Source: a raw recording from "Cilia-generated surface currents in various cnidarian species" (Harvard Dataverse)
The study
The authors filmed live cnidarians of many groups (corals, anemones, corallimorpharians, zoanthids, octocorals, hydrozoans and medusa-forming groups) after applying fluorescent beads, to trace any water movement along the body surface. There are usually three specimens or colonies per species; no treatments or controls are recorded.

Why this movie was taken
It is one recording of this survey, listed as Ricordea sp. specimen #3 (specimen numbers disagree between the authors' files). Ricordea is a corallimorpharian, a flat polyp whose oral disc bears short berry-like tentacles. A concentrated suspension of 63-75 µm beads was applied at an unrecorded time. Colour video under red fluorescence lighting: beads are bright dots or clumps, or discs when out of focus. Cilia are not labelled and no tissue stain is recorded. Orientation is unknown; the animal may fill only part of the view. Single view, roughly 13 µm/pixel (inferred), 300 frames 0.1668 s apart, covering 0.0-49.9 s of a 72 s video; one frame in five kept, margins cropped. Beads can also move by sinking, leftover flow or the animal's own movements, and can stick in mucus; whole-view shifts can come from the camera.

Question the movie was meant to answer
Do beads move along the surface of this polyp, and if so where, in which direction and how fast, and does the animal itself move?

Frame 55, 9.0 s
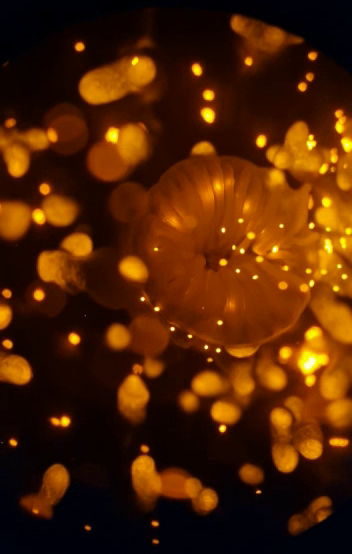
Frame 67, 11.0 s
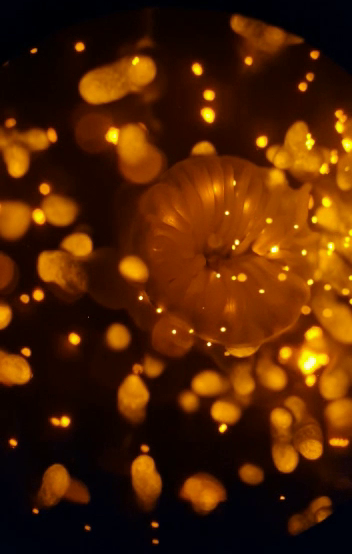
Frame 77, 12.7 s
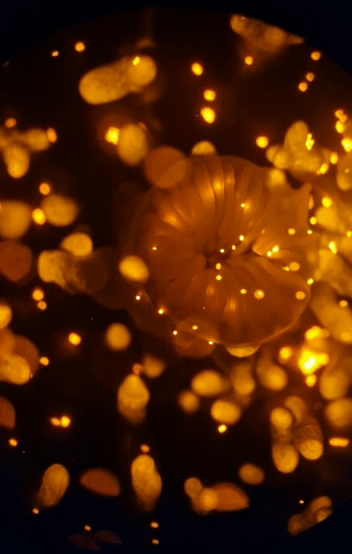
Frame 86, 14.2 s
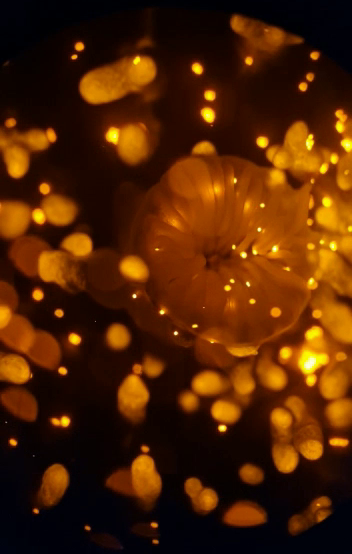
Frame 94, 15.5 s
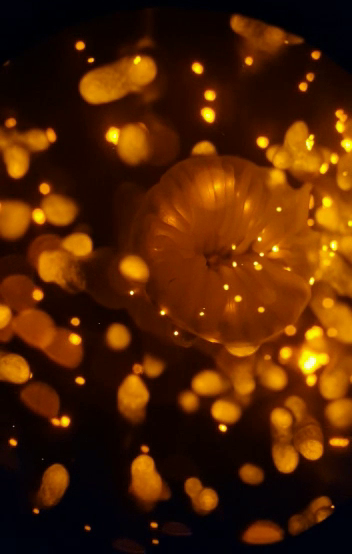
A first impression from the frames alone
A sharply focused bead creeps away from the cone against the overlying drift, then parks on the disc. The earlier notes treat rim beads as stuck or creeping inward. In the close-ups, one sharp bead separates from the rim row at about 9-14 s. It moves steadily away from the cone for about 20 s, then slows, bends and is almost still by about 40 s. The blurred discs above it cross the other way, toward and over the cone, so drift cannot carry it. By eye its pace is roughly ten times slower than the climbing beads, about tens of µm/s on the inferred scale. Its neighbours in the row take other routes: one climbs the cone at about 21-22 s and another stays lodged. Inference: the disc outside the cone may have a separate, slow outward route, such as a mucus sheet moved by cilia or a slow bottom eddy, with a divide at the cone's rim. This would be a second transport mode, distinct from the fast loops on the cone.

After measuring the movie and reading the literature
One bead creeps outward against the water drift
Beside the raised mouth of one Ricordea polyp, a single bead crept along the rim and then about 0.2 mm outward while blurred beads drifted the other way, but nine of twelve sharp bead tracks starting outside the cone on that flank went inward, and what moved this bead is untested.

What moved the bead cannot be decided from this file: it has no cilia arrest, mucus label, depth measurement or known orientation. The count also limits the claim. Of 12 sharp tracks starting outside the cone on this flank, nine end nearer the mouth, one is unchanged and two end farther, one of those by only 5 px before lodging. The finding is one bead in one polyp.

That bead's motion is real. Bead A is followed through all 300 frames. Over frames 55-201 it travels about 40 px, roughly 0.5 mm on an inferred scale, at a mean of about 21 um/s, and is nearly still after 45 s. Fixed spots drift only 1-2 px after frame 19. Seven template runs, about four distinct blurred discs, all go the other way at 14-16 px/s, and one crosses A's position while A moves left. Two flap-edge profiles shift only about 1-2 px. Motion of the flap's interior was not established, because that test failed its control in four of five patches.

The description needs correcting. Until about 18.5 s A slides along the rim at nearly constant distance from the mouth. It then goes outward by about 0.2 mm until 30 s and turns slightly back. It is about six times slower than moving beads on the cone, and only 2.4 times slower at its peak. Its neighbour B goes the other way and finally inward; C lodges.

Could the view have made this? A flat projection cannot tell sliding along a surface from rolling down it, and 'above' for the discs is inferred from blur. Keeping one frame in five does not create the path, since A moves under 1 px per frame, but the excerpt hides how the row formed and what A did later.

Local ciliary or mucus drag is the best single guess (about 40%): A keeps its focus and its glow on the rim suggests contact. Against it are the inward majority, the uneven speed and the lack of a repeat. A near-wall eddy, rolling, and a mucus thread or tissue movement remain open. Permitted sedimentation exceeds A's speed.

Two movies that appear to show the same polyp had no bead at that spot. Specimen 1 shows outward tracks elsewhere, without a denominator.

The source paper, PMC13111671, read in part, already reports beads moving toward and away from the mouth at once, and places Ricordea with predominantly outward currents. What is left as new is one slow path against the drift, too little to establish a second transport mode.

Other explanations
1. Slow near-wall eddy beside the cone: about 25%. For: opposite to the discs, heading rotates up-left, down-left, then up. Against: no closed loop, it parks. Flow near the wall was not measured.
2. Rolling or settling down tissue relief: about 20%. For: beads slightly dense, and the paper allows sedimentation up to 1 cm/min, about 167 um/s, well above A's speed; it ends parked. Against: image-y heading reverses and speed peaks mid-path, though uneven relief could do both. Orientation unknown.
3. An invisible mucus thread, or local shortening or surface movement of tissue: about 13%. For: the rim's bright edge fades and a dark gap opens over frames 45-94. Against: outer flap edges shift only about 1-2 px. Interior tissue motion is untested: my correlation test failed its own shift control in 4 of 5 patches.
4. Drift, splice or tracking error: about 2% for frames 55-240.

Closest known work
Nearest: PMC13111671 (opened, read in part), the same dataset, with coexisting inward and outward bead routes in Ricordea. Left as new: only one bead's slow rim-then-outward path against drift elsewhere in the water column, n = 1.
PMC13319206 (opened, passages read): black corals, ciliary flow toward the mouth, vortices, occasional ejection from the mouth; no rim-creeping bead.
PMC7200650 (abstract only): ciliary vortices in the boundary layer of Porites, with arrested cilia; supports an eddy as a rival.
PMC8795188 (abstract only): microplastics stay longer on coral than sediment; relevant only to parking.

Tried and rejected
- Tissue correlation next to the path: readings near zero, but a 6 px test shift was recovered in only 1 of 5 patches (oval tentacle), so the other four are discarded. The oval moved under 1 px rightward in each compared interval from frame 94.
- Census of sharp tracks: 9 of 12 inward, against a general outward route.
- Repeat search in two same-polyp movies: no bead at the site, uninformative.
- Edge readings with discs in the way (e.g. frames 103, 113) discarded.
- Phase-correlation drift contaminated by moving objects; fixed spots used instead.
- First census run failed on a typing error and gave no data.
- Crossing of A and B within 2.6 px: side-by-side passing, collision or height difference all fit, so it is not used as evidence for layers.

